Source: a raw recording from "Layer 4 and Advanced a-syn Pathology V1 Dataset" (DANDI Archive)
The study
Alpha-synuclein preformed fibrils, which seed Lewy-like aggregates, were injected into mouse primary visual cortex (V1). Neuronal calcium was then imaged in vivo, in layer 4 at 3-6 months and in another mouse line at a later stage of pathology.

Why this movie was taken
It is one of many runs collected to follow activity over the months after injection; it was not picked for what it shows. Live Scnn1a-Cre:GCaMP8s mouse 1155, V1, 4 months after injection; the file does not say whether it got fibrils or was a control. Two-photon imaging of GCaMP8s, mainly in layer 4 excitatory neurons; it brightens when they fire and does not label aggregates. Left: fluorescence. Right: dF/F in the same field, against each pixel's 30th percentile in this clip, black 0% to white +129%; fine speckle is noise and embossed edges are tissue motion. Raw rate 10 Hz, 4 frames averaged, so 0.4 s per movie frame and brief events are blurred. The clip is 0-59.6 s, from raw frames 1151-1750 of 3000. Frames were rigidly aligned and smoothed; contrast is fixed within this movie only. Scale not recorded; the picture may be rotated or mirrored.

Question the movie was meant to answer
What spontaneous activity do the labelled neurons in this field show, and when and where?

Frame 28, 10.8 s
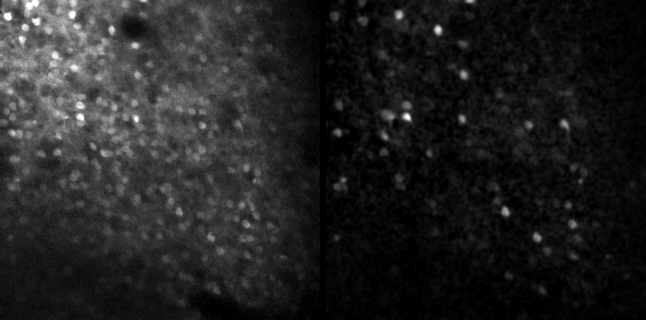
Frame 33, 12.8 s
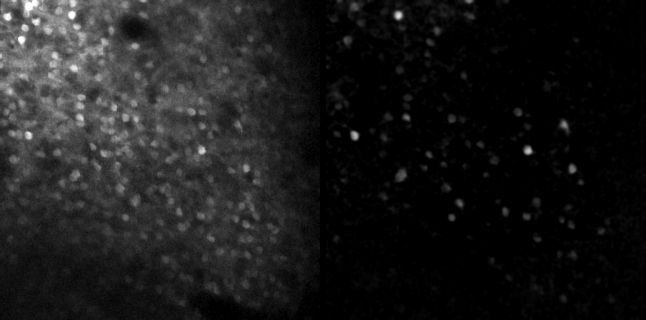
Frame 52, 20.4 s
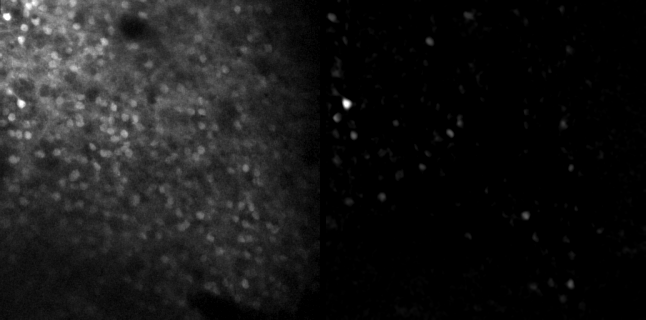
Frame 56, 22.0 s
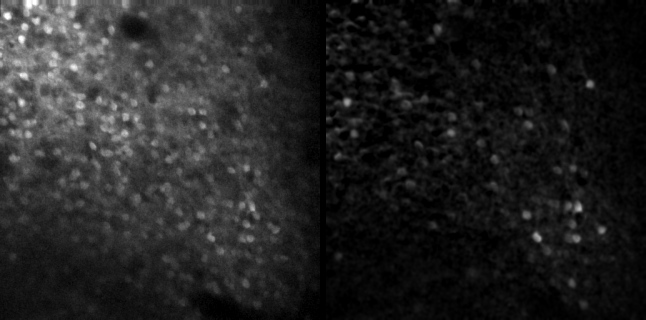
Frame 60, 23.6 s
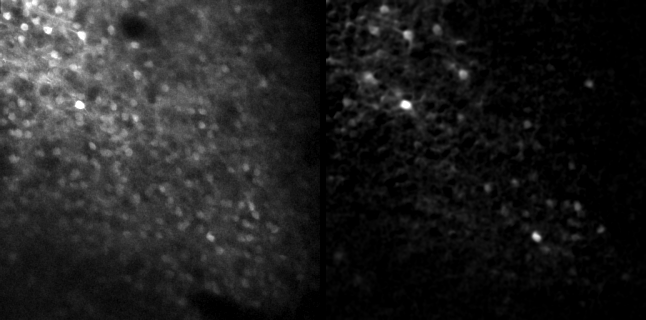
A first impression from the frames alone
The same far-side neuron appears raised around each main tissue-motion episode and stays up for seconds. Seen: a soma at one matching position is raised at 8.4-10.8 s, 22.0-25.2 s, 33.2-35.2 s and 56.8-59.6 s, and is not obvious in most sampled frames in between, such as 12.8-20.4 s and 40.8-54.4 s. The notes describe these bouts as separate cells or do not link them. Motion is noted at 8.4, 22.0-24.0, 31.6-32.0 and 55.2-58.8 s, so the bouts cluster close to movement. The signal is compact and outlasts the shift. Established: locomotion and arousal modulate many V1 neurons. Inference: this may be a movement- or arousal-coupled layer 4 cell. It could instead sit at the edge of the focal plane and brighten whenever the brain settles at a new depth. An early raised soma nearby at 0-3 s seems to lie slightly apart, so it was not counted.

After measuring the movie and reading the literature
One visual-cortex neuron brightens with tissue-motion bouts
In one minute of spontaneous activity, one neuron in mouse visual cortex brightened with all five large shifts of the brain tissue and stayed bright for seconds, which most likely reflects a known kind of movement- or arousal-linked cell, although a small change of focus depth could not be fully ruled out.

When a mouse moves, its brain shifts slightly under the microscope and many visual-cortex neurons change their firing. The first reader suspected that one neuron in the lower group of this field brightened around each shift. It does, but the cause is only partly settled.

What could not be tested comes first. No wheel, video or pupil record, depth marker or full-length run was available, and the cell could not be found in the same mouse's other fields. Movement and arousal are therefore inferences.

The neuron lies at x 211, y 237. Its brightening keeps one outline and centre, and its two lobes share one trace. It rises by about 55-100% in five bouts, near 7, 18, 22, 33 and 56 s, and lies at its floor at 42-54 s. The reader missed the bout at 18 s, inside a span called quiet; it too falls on a movement.

Alignment had hidden most of the motion, so I recovered it from the padded borders. All 5 of 5 large motion clusters carry a rise, and 0 of 50 still windows do; at a lower threshold two single-frame steps had none, giving 4 of 6. Speed smoothed over about 2 s predicts the trace with r 0.84. When every cell is fitted in its own best way, this one ranks second of 154, above the field-wide chance maximum of 0.79. It is not unique, and it was also mildly raised at 0-6 s without motion.

Is it focus? The cell is brightest at 24-25 s, when the tissue is back in place, and lateral position explains only 28% of its signal. Local background texture is the same when the cell is bright as in still frames when it is dimmer. Yet whole-field texture does follow the cell (r 0.77), and background components plus time and position explain 59-82% of its signal. Coupling to motion survives their removal (partial r 0.62-0.67). Unlabelled activity could change texture as well, so a small depth shift is unlikely but open. Somata are reported to be far less sensitive to this than boutons.

The best account, at about 0.72, is a neuron driven by movement or arousal. No cell in the five other movies clearly passed the same test. Such cells are known: in the nearest study, 28-47% of V1 excitatory cells respond to running, and layer 4 behaves like layer 2/3. Fibril-injected mice show stronger whisking responses in somatosensory cortex, but this mouse's group is unknown. No source paper was found. This is one real example of an ordinary phenomenon.

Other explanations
1. Axial shift or a new focal depth after each movement: about 0.18. For: the main component of whole-field background texture follows the cell (r 0.77) and whole-field similarity to the quiet template falls as it brightens (r -0.78); two local texture components plus time and displacement explain 59% of its variance, five explain 71%; the field has both positively and negatively related cells (18% and 23% at p<.05); one vessel outline enlarged at 8-11 s (1276 v 1096). Field-wide activity of unsegmented cells and neuropil would change texture too, so this is not decisive. Against: local texture is no different when the cell is bright and the tissue is back (0.935) from still frames at 12.8-16 s (0.936) and 0-6 s (0.937), though it does drop at the largest motion (0.921); the vessel was unchanged at 57-59 s (1090) with the cell bright; motion coupling survives removing texture components.
2. Lateral misregistration: under 0.03. Stable centroid; same result for any radius or ring weight (r 0.83-0.84).
3. Whole-field or neuropil brightening: under 0.03. Ring nearly flat; median cell r -0.01 with the motion model.
4. Chance alignment of a slow, active cell with five bouts: about 0.06. Own maximum under shifts 0.49; field-wide 0.79; observed 0.84.
5. Fibril-related hyper-reactivity: not testable; group unknown.

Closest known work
Nearest: PMC5030095 (Pakan 2016; passages read). Two-photon calcium imaging in mouse V1 including 331 layer 4 excitatory cells; 28% of excitatory cells respond to running in darkness and 47% with visual stimuli, about 10% are suppressed in darkness, and layer 4 resembles layer 2/3. Same: V1 cells active with movement, with others unresponsive or suppressed. Differs: running recorded, GCaMP6f, no fibrils. Left as new here: nothing beyond one further example in an alpha-synuclein dataset.
PMC5289925 (passages read): single-cell locomotion correlations in V1 from -0.30 to 0.81, stable over 14 days. Same: coupling of this size. Differs: running speed measured.
PMC8643497 (passages read): 9 months after striatal fibrils, layer 2/3 somatosensory cells respond more to whisking. Same: fibril model, movement-linked activity, 10 Hz. Differs: area, layer, age, control group.
PMC7318612 (passages read): micron-scale z shifts during running change bouton brightness in V1; somata about 10 um wide are said to change little. The main artefact rival.
PMC11888233, PMC8967903 (found in a check, not opened): locomotion modulation differs across V1 cells and areas.

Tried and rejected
Motion from the residual shift alone: it wraps at 0.5 px because of whole-pixel alignment, hence the border-padding method. Two abutting cells: lobe r 0.985. A far-side effect: coupling does not vary with x (r -0.04) and only weakly with y (-0.14). A field-wide rise with motion: median cell r -0.01. The claim that this is the single best motion-locked cell: dropped, second of 154 once every cell gets its own best fit. A clean exclusion of depth change: dropped after whole-field texture followed the cell (r 0.77). Tracking the cell into same-mouse movies: failed registration, best 0.23-0.38 at edge overlaps against 0.98 for a within-movie control.

Processing: the baseline is a per-pixel 30th percentile within this clip, so bout size depends on the excerpt, but the raised soma is plain in the left panel too. Averaging four frames blurs onsets to 0.4 s and would dim, not brighten, a moving soma (inference). A one-minute excerpt can make five coincidences look like a rule; the full run was not available.

